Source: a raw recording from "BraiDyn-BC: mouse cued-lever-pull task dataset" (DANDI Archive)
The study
25 mice were imaged over 15 sessions while learning to pull a lever for water, to relate cortex-wide activity to movement and behavioural change. The same mice were also imaged at rest and, under anaesthesia, during sensory stimulation.

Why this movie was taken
It is a resting-state recording after training day 1, with the animal satiated; no tones or rewards, lever free to pull. Head-fixed awake female, VGluT1-Cre::Ai162, 109 days old. GCaMP6s in excitatory neurons reports population calcium, not single cells, through the intact skull. Left panel: blue-excited fluorescence, fixed contrast. Right panel: blue minus violet dF/F, brighter = more active, -4.3% (black) to +30.4% (white), relative to each pixel's 25th percentile in this clip; some blood-flow signal may remain on vessels. Olfactory bulbs top, visual cortex bottom, left hemisphere left (the picture may be rotated or mirrored). 199 frames, 0-59.4 s, about 0.3 s each (9 raw frames averaged), so faster events are blurred; an excerpt of a longer recording, not chosen for content. Scale not recorded. Lever pulled at 12.5, 13.1-13.4 and 40.2 s; no licks. Body movement (2 s means, session average 1) is highest at 12-14 s (3.3), then 34-36 s (2.5) and 4-6 s (2.3).

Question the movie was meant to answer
Where and when does cortical activity change without a task, is it similar in the two hemispheres, and does it relate to lever pulls or body movement?

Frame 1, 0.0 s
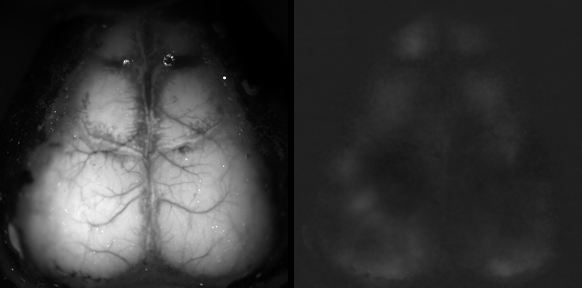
The dorsal cortex of this awake mouse, with the olfactory bulbs in front and visual areas behind, is a sheet of excitatory neurons that exchange signals within each hemisphere and, through the corpus callosum, across the midline. VGluT1-Cre drives GCaMP6s in these cells, so spiking lets calcium in and raises fluorescence; each patch sums many cell bodies and their neuropil, and the indicator's decay smears activity over a second or so. From other work, resting cortex is never silent: mirrored areas tend to rise together, and limb movement, whisking and arousal can recruit much of the sheet. With no tones or rewards and a sated animal, the recording asks how much of that happens unprompted, and whether it follows movement or lever pulls.

At this moment the cortex is in a quiet state. Most of it sits near its own low baseline, and the medial parietal and somatosensory territory, especially on the left, lies slightly below it. Mild activity persists in the olfactory bulbs, stronger on the left, in both frontal areas, in a small left lateral patch, probably sensory cortex, and along the posterior margin of both hemispheres. The pattern is thus only roughly bilateral. No lever pull has occurred yet; sniffing might explain the bulb signal, but breathing is not measured here.

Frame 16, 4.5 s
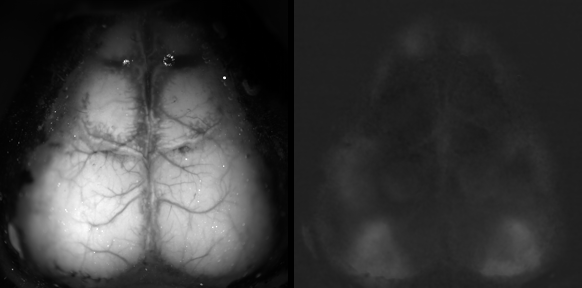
Over these 4.5 s the cortex passes activity between regional networks, with the hemispheres mostly in step. Posterior and lateral areas first fall below baseline, though unevenly: at 0.6-0.9 s left visual cortex is deeply low while a patch of right visual cortex becomes active. By 1.2-1.5 s frontal motor cortex and a midline strip, probably retrosplenial, rise on both sides while medial somatosensory territory dips. The frontal activity peaks near 1.8 s and extends into a mirrored anterolateral band, perhaps face and mouth cortex, which fades from the front backward and lasts longest at its lateral end, until about 4 s. At 4.5 s both visual cortices are active in matching wedges, and the olfactory bulbs are mildly active again.

The mirroring fits callosal coupling or shared thalamic and neuromodulatory drive. The dips probably reflect reduced firing, though imperfectly corrected blood volume could contribute. No lever was pulled. The visual rise falls within the 4-6 s movement increase, and movement-linked arousal raises visual activity in other mouse studies, but visual input or an eye movement could also explain it, and 2 s averages cannot show which came first.

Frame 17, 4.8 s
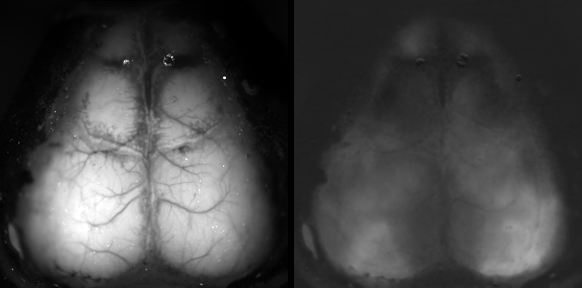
Within about 0.3 s, excitatory activity jumps from the paired visual areas to much of the dorsal cortex. The visual cortices strengthen, and parietal, somatosensory and right medial frontal territory joins in, while the anterolateral frontal areas and the posterior midline, probably retrosplenial, lag. The hemispheres rise together but not equally: right visual cortex and its lateral border, perhaps auditory or temporal association cortex, respond most, although the two visual wedges were similar just before.

Such a wide, near-simultaneous rise suggests shared drive from thalamus or arousal systems more than slow cell-to-cell spread, though averaging hides any fast sequence. Sensory input or an eye movement could add the right-sided excess. The onset is fast for a blood-volume response, and the image does not shift, so tissue motion is an unlikely source; vessels and surface glints stand out dark because no responding neurons lie in them. The rise falls in the 4-6 s movement bout, without a lever pull, consistent with a movement link but not proof.

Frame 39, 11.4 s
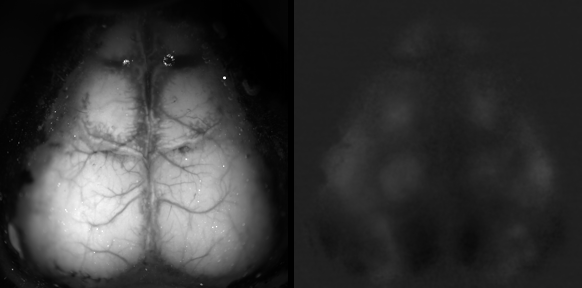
The cortex turns the broad rise into a strong, area-specific event, switches networks, then settles. At its peak, 5.4-6.0 s, the olfactory bulbs, visual cortices and an oblique parietal-somatosensory band are highly active on both sides, while paired anterolateral frontal areas fall below baseline, deepest near 7 s. By 8.1 s this reverses: the frontal band is active in mirror image and the bulbs dip, while paired medial patches, probably trunk or limb somatosensory cortex, fade slowly.

The opposite frontal change argues against purely uniform arousal drive. Shared thalamic input or callosal coupling could keep the hemispheres matched, with inhibition perhaps quieting frontal cortex. The areal borders and the opposite signs favour neural activity over motion.

The visual cortices match less well: the right outlasts the left at 8.1 s, then a left posterior patch switches on near 9 s and lasts to 10.8 s. At 10.5-10.8 s the bulbs and both medial patches briefly rise again while lateral frontal cortex dips slightly, a small copy of the bout pattern when body movement is only a little above average. By 11.4 s only faint frontal, lateral and left medial patches remain, before any lever pull.

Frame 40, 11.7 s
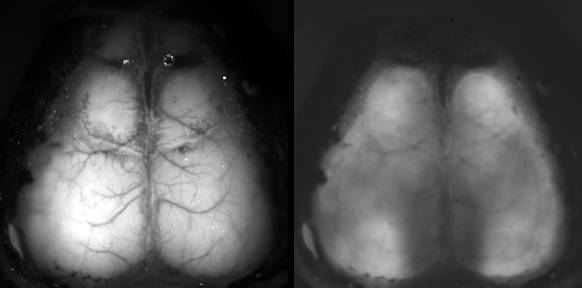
The cortex goes from near quiet to a sheet-wide rise within about 0.3 s, roughly mirrored across the midline. Excitatory neurons in the frontal motor areas and the visual cortices respond most, up to about 20%, somatosensory and lateral territory rises moderately, and the posterior midline, probably retrosplenial, rises least. Unlike at 4.8 s, the frontal areas join at once; the olfactory bulbs stay near baseline, so any shared drive is not reaching all imaged tissue equally.

This speed suggests a burst of firing synchronised by thalamic or arousal input, with callosal links helping to match the sides. It is fast for a blood-volume response, and a brighter lamp would have lifted the bulbs and surface glints as much. The object beside left posterior cortex brightens in proportion to the visual cortex next to it, so it probably just scatters cortical light.

The rise precedes the first lever pull, at 12.5 s, by about 0.8 s. It could reflect preparation, waking arousal or small movements already under way; the 2 s movement averages cannot separate these.

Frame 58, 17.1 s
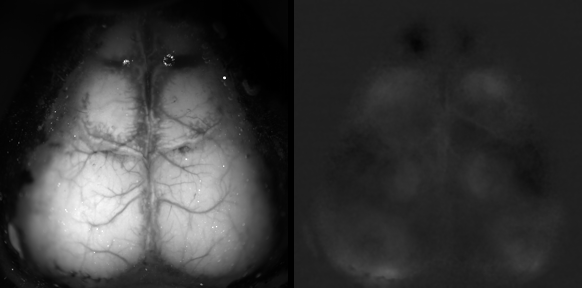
The cortex passes activity from front to back through the largest movement bout and both lever pulls, then falls nearly quiet. At 12.6 s, just after the first pull, frontal activity has collapsed while paired medial patches, probably limb and trunk somatosensory cortex, and the olfactory bulbs are active. The patches were equal at 11.7-12.3 s; from 12.6 s they part, the left climbing to 16% at 13.5-13.8 s and the right settling near 9%, as anterolateral frontal cortex drops below baseline on both sides. Activity then extends along the parietal band into visual cortex, peaking at 15.3 s in the left posterior area; both sides remain active at 16.2 s.

Touch and proprioceptive feedback from moving limbs could drive the patches. The study's lever is pulled with the right forelimb, so a left excess starting with the pull fits contralateral limb cortex; in other mice, forelimb displacement activates contralateral forelimb somatosensory and motor cortex (PMC10097678). Slower arousal or visual input could drive the late posterior rise. Inhibition may quiet frontal cortex, though delayed blood-volume change could contribute to the dip and late signal.

A similar bulb, parietal and visual pattern with frontal suppression appeared at 6.0 s without a pull, favouring general movement or arousal for the shared pattern, with the left bias the better candidate for the pull itself. By 17.1 s weak frontal and posterior signals remain, and the bulbs lie below baseline.

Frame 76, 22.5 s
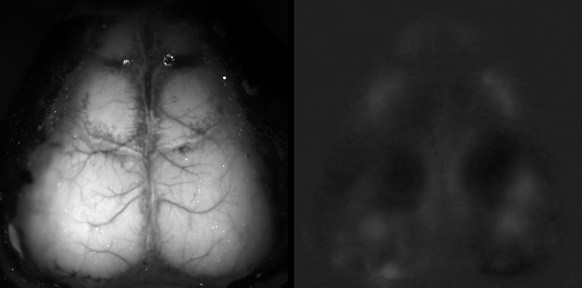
The cortex keeps generating large events without a lever pull and outside the three highest movement bouts. Activity first builds in left posterior visual cortex at 17.7-18.9 s, with a weaker right counterpart, while paired medial patches, probably limb or trunk somatosensory cortex, rise and more lateral visual territory dips. Two frontal bursts follow. At 19.8 s excitatory activity is high across both frontal areas, strongest in right anterolateral cortex, about 19%, with a weaker rise over most of the sheet. It subsides by 20.4 s, and at 21.0 s a larger burst, again stronger on the right, takes in most of anterior and somatosensory cortex while right posterior visual cortex stays at or below baseline. The bulbs stay near baseline through both peaks and rise faintly as the second fades.

These bursts share the frontal part of the 11.7 s event, so that part need not be preparation for a pull. Spontaneous arousal or thalamic drive is plausible, as are small movements, since body movement is slightly above average here. Their fall, by half in about 0.3-0.5 s, lies within the half-decay reported for GCaMP6s in other transgenic mice (PMC4177405).

By 22.5 s the medial patches have swung below baseline on both sides, wider on the right, perhaps through reduced firing or delayed blood-volume change, while narrow anterolateral bands and unequal posterior patches stay mildly active.

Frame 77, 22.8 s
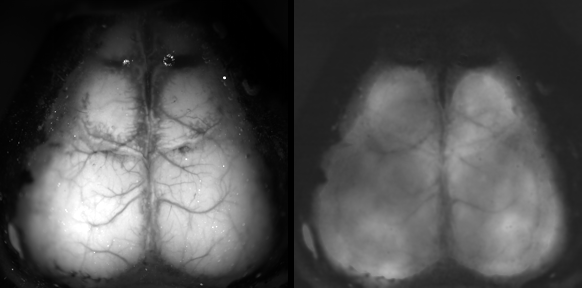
The cortex shifts within about 0.3 s from mixed, weak activity to a sheet-wide rise in both hemispheres, somewhat stronger on the right. Fluorescence climbs most in right posterior visual cortex, at the left posterior margin and in frontal motor areas. The medial somatosensory patches leave their dip and gain as much as their surroundings, about 11-14%; left lateral somatosensory cortex now lags most, and the olfactory bulbs stay near baseline.

Much of the earlier relief persists: anterolateral frontal cortex and the posterior patches were already the more active places. A broad common input, perhaps thalamic or arousal-related, may therefore be adding to regional activity already under way. The rise comes without a lever pull, while body movement is about average, so spontaneous drive or small unresolved movements could explain it.

The rise is too fast for blood volume. It spares the bulbs and the surface glints, and the image does not shift, so a lamp or motion artefact is unlikely; the object beside left posterior cortex brightens only as much as its neighbouring visual cortex predicts.

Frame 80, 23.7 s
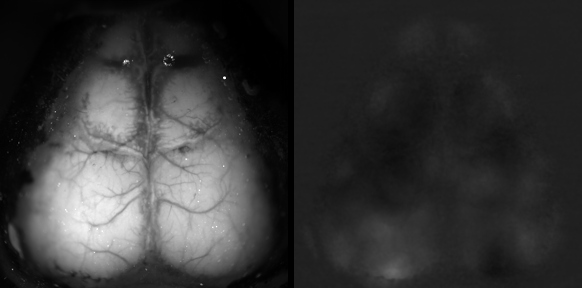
The cortex returns to a weak, regional pattern within 0.9 s of the broad rise. The left posterior visual margin stays active throughout, while the right visual focus weakens first and part of right posterior cortex ends below baseline. Paired somatosensory areas also dip, more widely on the left, faint anterolateral frontal bands remain, and the olfactory bulbs stay near baseline. The posterior areas are therefore mismatched even as more anterior cortex stays roughly mirrored, perhaps through local visual or thalamic input; the dips could be reduced firing or residual blood-volume signal.

Frontal signal halves in about 0.4 s and is nearly gone by 23.7 s. That is brisk, but within the half-decay of about 0.4-0.5 s reported for GCaMP6s in other transgenic mice (PMC4177405), so a short synchronous burst that simply stopped is the best reading. Whether it is normal is open: in some GCaMP6 mouse lines, brief bilateral events above 10% are epileptiform (PMC5604087), mostly in crosses other than this one, and no electrode was recorded here. No lever was pulled.

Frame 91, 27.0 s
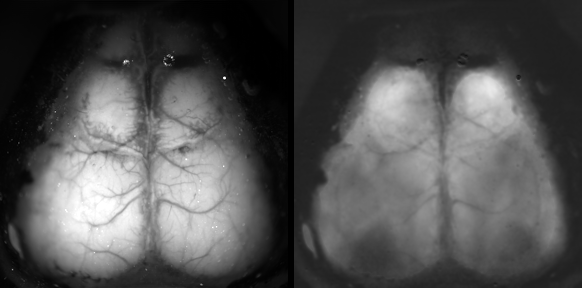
The cortex holds its paired medial somatosensory areas, probably limb and trunk, in a dip, then hands activity from visual to frontal areas. The left dip is deepest near 24.0 s; by 24.9 s the dips form matching ovals that last to 26.1 s, broken only by a small lift at 25.5 s. Frontal bands and posterolateral visual patches stay mildly active, the right patch stronger at 24.3 s. The slow, bilateral course of the dips suggests reduced thalamic drive or local inhibition, though blood volume could contribute.

At 25.5 s medial frontal and retrosplenial cortex rise together, to about 6-8%, while the ovals stay lower. Then visual cortex leads on both sides at 26.4 s, at 13-18%, and by 27.0 s has fallen to 3-8% as both frontal areas reach 24% and the ovals fill. A common brightness change cannot produce this exchange: the object beside left posterior cortex dims along with visual cortex while frontal cortex is still climbing. Successive network activation, through thalamus or long-range cortical links, is more likely; the visual drop is close to the limit of GCaMP6s decay, so firing there must have stopped early. No lever was pulled, and this lies outside the three highest movement bouts.

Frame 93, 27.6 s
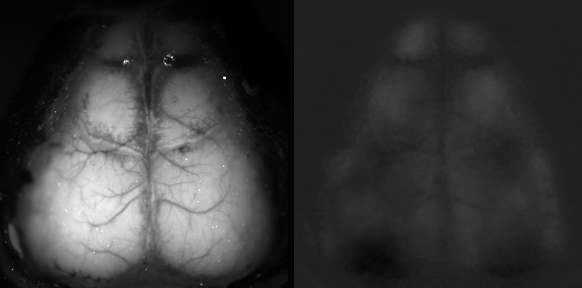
The cortex drops back to a weak regional pattern within 0.6 s, leaving the visual areas suppressed on both sides and the frontal areas only faintly active. Frontal signal halves in about 0.3 s and is near 3-4% by 27.6 s. This is at the quick end of what is reported for GCaMP6s in other transgenic mice (PMC4177405), so the frontal burst was probably short and ended abruptly, perhaps cut off by inhibition; partly overcorrected blood signal could steepen the fall.

The visual dip stays in the same paired areas as the frontal signal falls away, deeper and wider on the left. Reduced thalamic or visual drive, or local inhibition, could lower firing there, though blood volume could contribute. A weaker dip remains in lateral somatosensory cortex, clearest on the right.

The olfactory bulbs instead rise mildly, more on the left, as the cortex falls, perhaps with sniffing. No lever was pulled.

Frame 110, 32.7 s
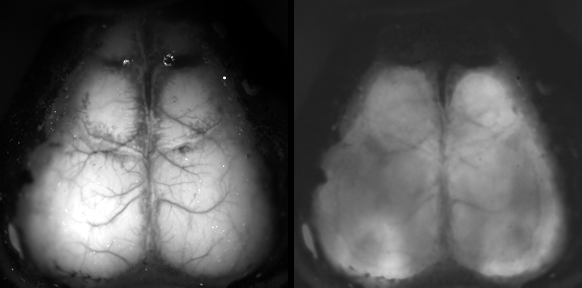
The cortex alternates between frontal-midline and visual activity, with medial somatosensory cortex following its own course. At 28.5 s both frontal areas, a midline strip, probably retrosplenial, and paired lateral patches rise while the visual dip deepens on both sides, supporting a real suppression. The medial somatosensory ovals are lowest at 29.1 s, and by 29.4 s posterolateral visual cortex has recovered.

At 29.7 s a sheet-wide burst follows, 14-18% in frontal and visual cortex but only about 5-6% in the ovals, and it is gone by 30.3-30.6 s as the bulbs peak mildly. At 30.9 s mirrored anterolateral bands, perhaps face and mouth cortex, are active during a second visual dip; by 31.8 s the ovals stand slightly above their suppressed surroundings. These reversals suggest shifting thalamic drive and local inhibition, matched by callosal links.

The strong 32.7 s rise is again uneven, greatest in right frontal cortex and the posterior visual margins, with the ovals now fully involved and the bulbs low. Successive bursts thus recruit different areas, which suggests varying drive more than one repeating signal. They come without a lever pull and while movement is near or modestly above average, before the 34-36 s movement bout, so arousal or early movement is possible.

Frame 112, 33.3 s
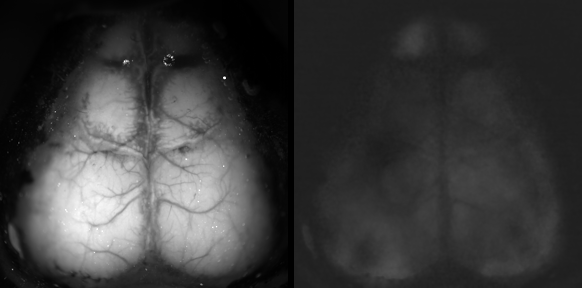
The cortex falls from the broad rise to near baseline within 0.6 s, leaving a weak regional pattern. The right frontal peak almost disappears, in step with the rest of the sheet, halving in about 0.3 s. That is at the quick end of GCaMP6s decay in other transgenic mice (PMC4177405), so the shared drive was probably brief and stopped everywhere at nearly the same time, as a common thalamic or neuromodulatory source could do.

Regional differences outlast the fall. The posterior visual margins stay mildly active on both sides, while a focus inside each visual area remains lower than its surroundings, deeper on the left. Left lateral somatosensory cortex also stays low. Local inhibition or uneven thalamic drive could maintain these contrasts, though residual blood volume is possible.

The olfactory bulbs rise as the cortex falls, more on the left, as around 27.6 and 30.0 s. Sniffing may explain this, perhaps tied to the same arousal change, but breathing is not measured. No lever was pulled.

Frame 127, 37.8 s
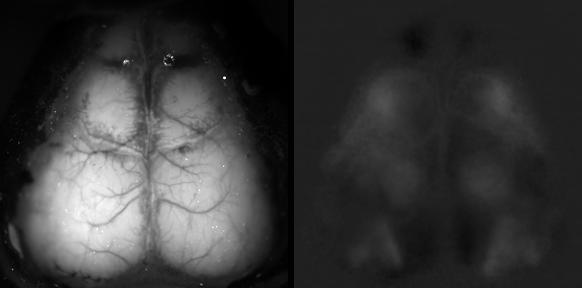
The cortex runs its movement-bout sequence again, without a lever pull. By 34.2 s paired visual and frontal areas are active while the medial somatosensory ovals, probably limb and trunk, stay low. The ovals then climb and peak near 35.4 s, larger and stronger on the right, 20% against 14%, as anterolateral frontal cortex drops below baseline on both sides and stays low to 36.6 s; the bulbs peak at 35.7 s. By 37.8 s the mirrored frontal areas have recovered, faint ovals and visual wedges remain, and the bulbs are low.

This combination of active bulbs and ovals with suppressed frontal cortex has now appeared in all three highest movement bouts, favouring body movement over the lever. The side does differ: the left oval led after the right-forelimb pulls, the right leads here. Limb feedback probably drives the ovals, so their balance may report which limbs move, and inhibition may quiet frontal cortex, though blood volume could contribute. Here visual cortex leads, whereas it followed at 12-16 s, so visual input or arousal may vary.

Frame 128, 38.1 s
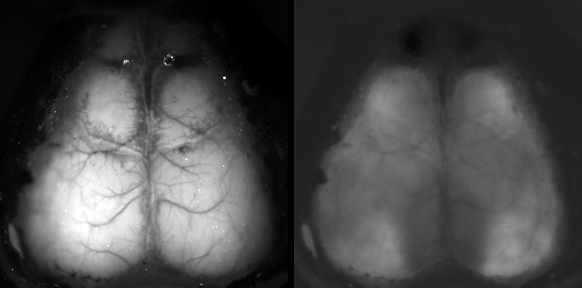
The cortex jumps within 0.3 s to a sheet-wide rise that keeps much of the regional pattern already present. Excitatory signal is greatest in both frontal areas and both visual wedges, which were mildly active just before; the posterior midline between the wedges, probably retrosplenial cortex, stays lowest. The medial somatosensory ovals rise too, but blend into their surroundings, so limb-related activity is not leading. The two hemispheres are closely matched.

The visual and frontal areas gain more than the midline, as a real burst from shared thalamic or arousal drive would. The olfactory bulbs stay below baseline, deepest on the left, so brighter light over the whole image cannot explain it; the object beside left posterior cortex brightens only as its neighbouring cortex does.

The next lever pull is about 2 s away, and similar rises occurred without one, so preparation is not established.

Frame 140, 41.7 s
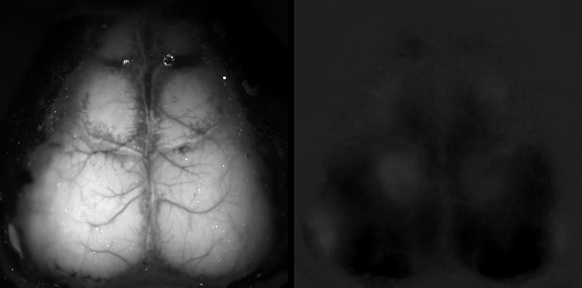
The cortex turns from the broad rise to a compact motor-somatosensory event around the third lever pull, then suppresses its visual areas. The common signal peaks at 38.4 s, more than halves by 38.7 s and falls below baseline over visual and midline cortex by 39.3 s, sparing mirrored anterolateral frontal bands.

At 39.6 s, about 0.6 s before the pull registers at 40.2 s, both frontal areas, about 10%, and the paired medial ovals, about 6%, rise together, with the olfactory bulbs mildly active and visual cortex low; by 39.9 s this is already fading. Feedback from a completed pull therefore cannot start the ovals; motor preparation, or limb movement already under way, probably does. By 40.5 s frontal activity is gone while the ovals rise a second time, the left to 5% and the right to 2%, and the left outlasts the right. The same left excess followed the first pulls, as expected in cortex opposite a pulling right forelimb.

Visual cortex instead dips, first deeper on the right, then strongly on both sides by 41.7 s. The late visual rise at 12-16 s is thus not a fixed consequence of pulling; arousal or movement size may decide it, though blood volume could deepen this dip.

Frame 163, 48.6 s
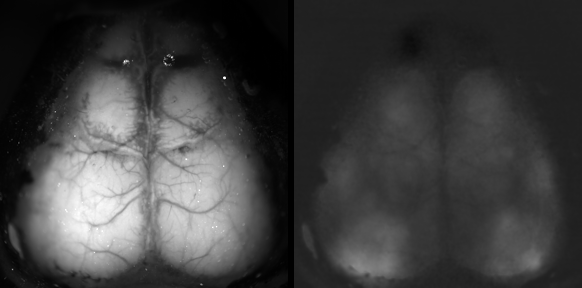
The cortex leaves its visual suppression one hemisphere at a time, then builds a large frontal-visual event without a lever pull and while body movement is below average. At 42.9 s a right posterior visual focus is active while left visual cortex is still deeply low, so callosal links or shared drive do not always keep the sides in step. Both sides are active by 44.1 s. At 45.0 s paired medial frontal, lateral, probably sensory, and retrosplenial areas join, while the medial somatosensory ovals stay low. At 45.3 s a mirrored anterolateral frontal burst reaches about 12% and fades within a second.

From 45.6 to 47.1 s the visual foci move laterally, the right by switching to a lateral spot and the left by spreading, perhaps as activity passes to different visual areas. At 46.8 s the bulbs and ovals rise modestly while frontal cortex is near baseline, a faint bout-like pattern in a still period. The left visual focus passes the top of the display by 47.1 s, and at 47.4 s the anterolateral frontal bands jump abruptly to 18% on both sides, with little midline rise. Slow visual build-up and sudden frontal onset point to separate drives. At 48.6 s weaker frontal and visual activity remains. Arousal or small facial movements could contribute.

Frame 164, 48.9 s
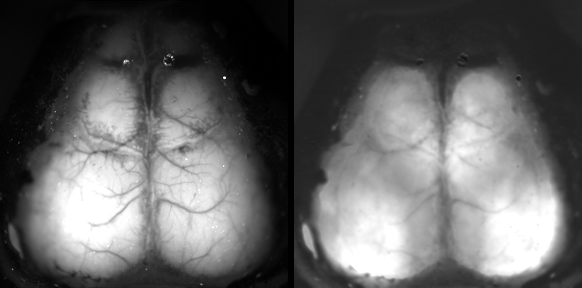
Within about 0.3 s, the cortex goes from a weak frontal-visual remnant to the largest sheet-wide rise so far, about 21% averaged over the sheet. Both visual cortices reach the top of the display range, so their true peaks are hidden, and the active area is especially wide in right posterolateral cortex, although the left visual focus was slightly stronger just before. Frontal motor areas, medial cortex beside the midline and the medial somatosensory ovals, each more on the right, also climb. Lateral somatosensory cortex on both sides lags, and the bulbs stay near baseline.

The bulbs and surface glints hardly change and the image does not shift, so this is light from the cortex itself. The rise redraws the regional pattern and shifts the balance to the right, as a burst of firing would, perhaps thalamic or arousal-driven with added visual input. There is no lever pull, and body movement is well below average, so general body movement is an unlikely cause; small facial or eye movements remain possible.

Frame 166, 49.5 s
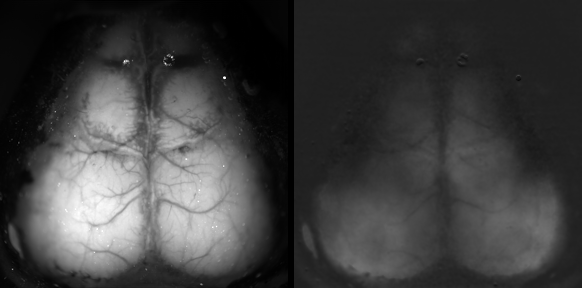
The cortex loses most of the sheet-wide rise within 0.6 s, but its visual areas hold on longest. Excitatory signal is nearly halved by 49.2 s, and by 49.5 s the frontal areas are only slightly above baseline and the lateral frontal and left lateral somatosensory territory is at or near it. This is at the quick end of GCaMP6s decay in other transgenic mice (PMC4177405), so the burst must have been brief and ended almost at once across the sheet.

What survives has its own shape. Right visual cortex stays most active along its lateral border, while the left keeps a weaker, more diffuse posterior signal, and mild activity remains in paired medial parietal-somatosensory territory, more on the right. This supports a right-weighted visual burst, perhaps sustained by local or thalamic input. The olfactory bulbs stay near baseline. No lever was pulled.

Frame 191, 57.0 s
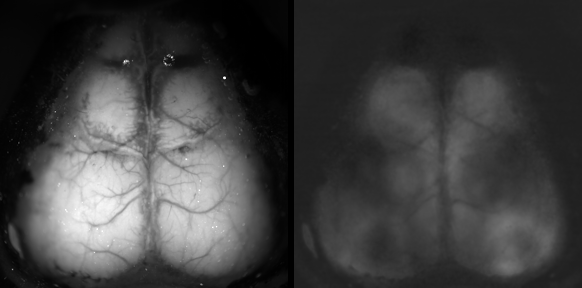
The cortex alternates visual and frontal events while its visual foci swing into suppression and back. Visual cortex leads a rise at 51.0 s, then anterolateral cortex dips on both sides. By 52.5 s a posterior focus in right visual cortex reaches the display floor. At 52.8 s, with the left focus now low too, both frontal areas burst to about 20%: frontal excitation and visual suppression coexist. Reduced visual or thalamic drive plus local inhibition could do this; blood volume may deepen the troughs.

At 54.0 s the balance reverses in a sheet-wide burst led by right visual cortex, 24%. The olfactory bulbs then rise to 8% by 54.9-55.2 s, more on the left, as lateral frontal cortex dips and the medial ovals sink to baseline. Bulb activity, perhaps sniffing, can therefore occur without active ovals, even though movement is raised here (1.9).

Mirrored anterolateral bands flash at 55.2 s, and at 55.8 s both frontal areas and right visual cortex reach 18%, with the ovals lowest. All this is gone by 56.7 s. At 57.0 s frontal activity is rising again in mirror image, active right visual cortex surrounds a weaker centre, and the left visual focus is low. No lever was pulled. The visual recovery after each trough could be rebound or new input.

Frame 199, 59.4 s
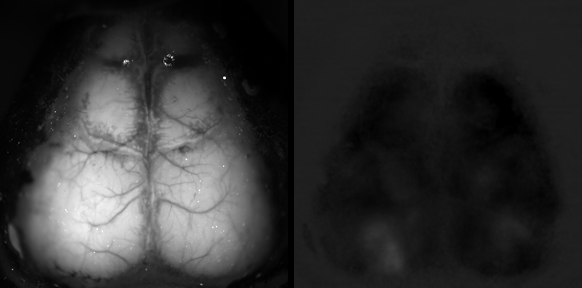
The cortex swings from a sheet-wide rise into a deep trough, then starts to recover in its visual areas. At 57.3 s frontal areas and the posterior visual margins lead at 14-18%, and by 57.9 s nearly all of it is gone, another brief synchronous burst. By 58.5 s lateral frontal-somatosensory territory and both visual foci, about 30% of the sheet, reach the display floor, hiding their true depth. The medial somatosensory ovals stay near baseline, left clearer first and right by 58.8 s, so suppression was probably regional, through inhibition or reduced thalamic drive, perhaps with blood volume after a run of bursts.

By 59.4 s the left visual focus, among the deepest troughs, is mildly active and the right follows weakly, suggesting rebound or renewed visual input. No lever was pulled. Across the clip, regional activity changes without a task and is usually but not strictly mirrored; bulb-oval activity with frontal suppression tracks the largest movement bouts better than lever pulls, while a left excess in the ovals follows the pulls.

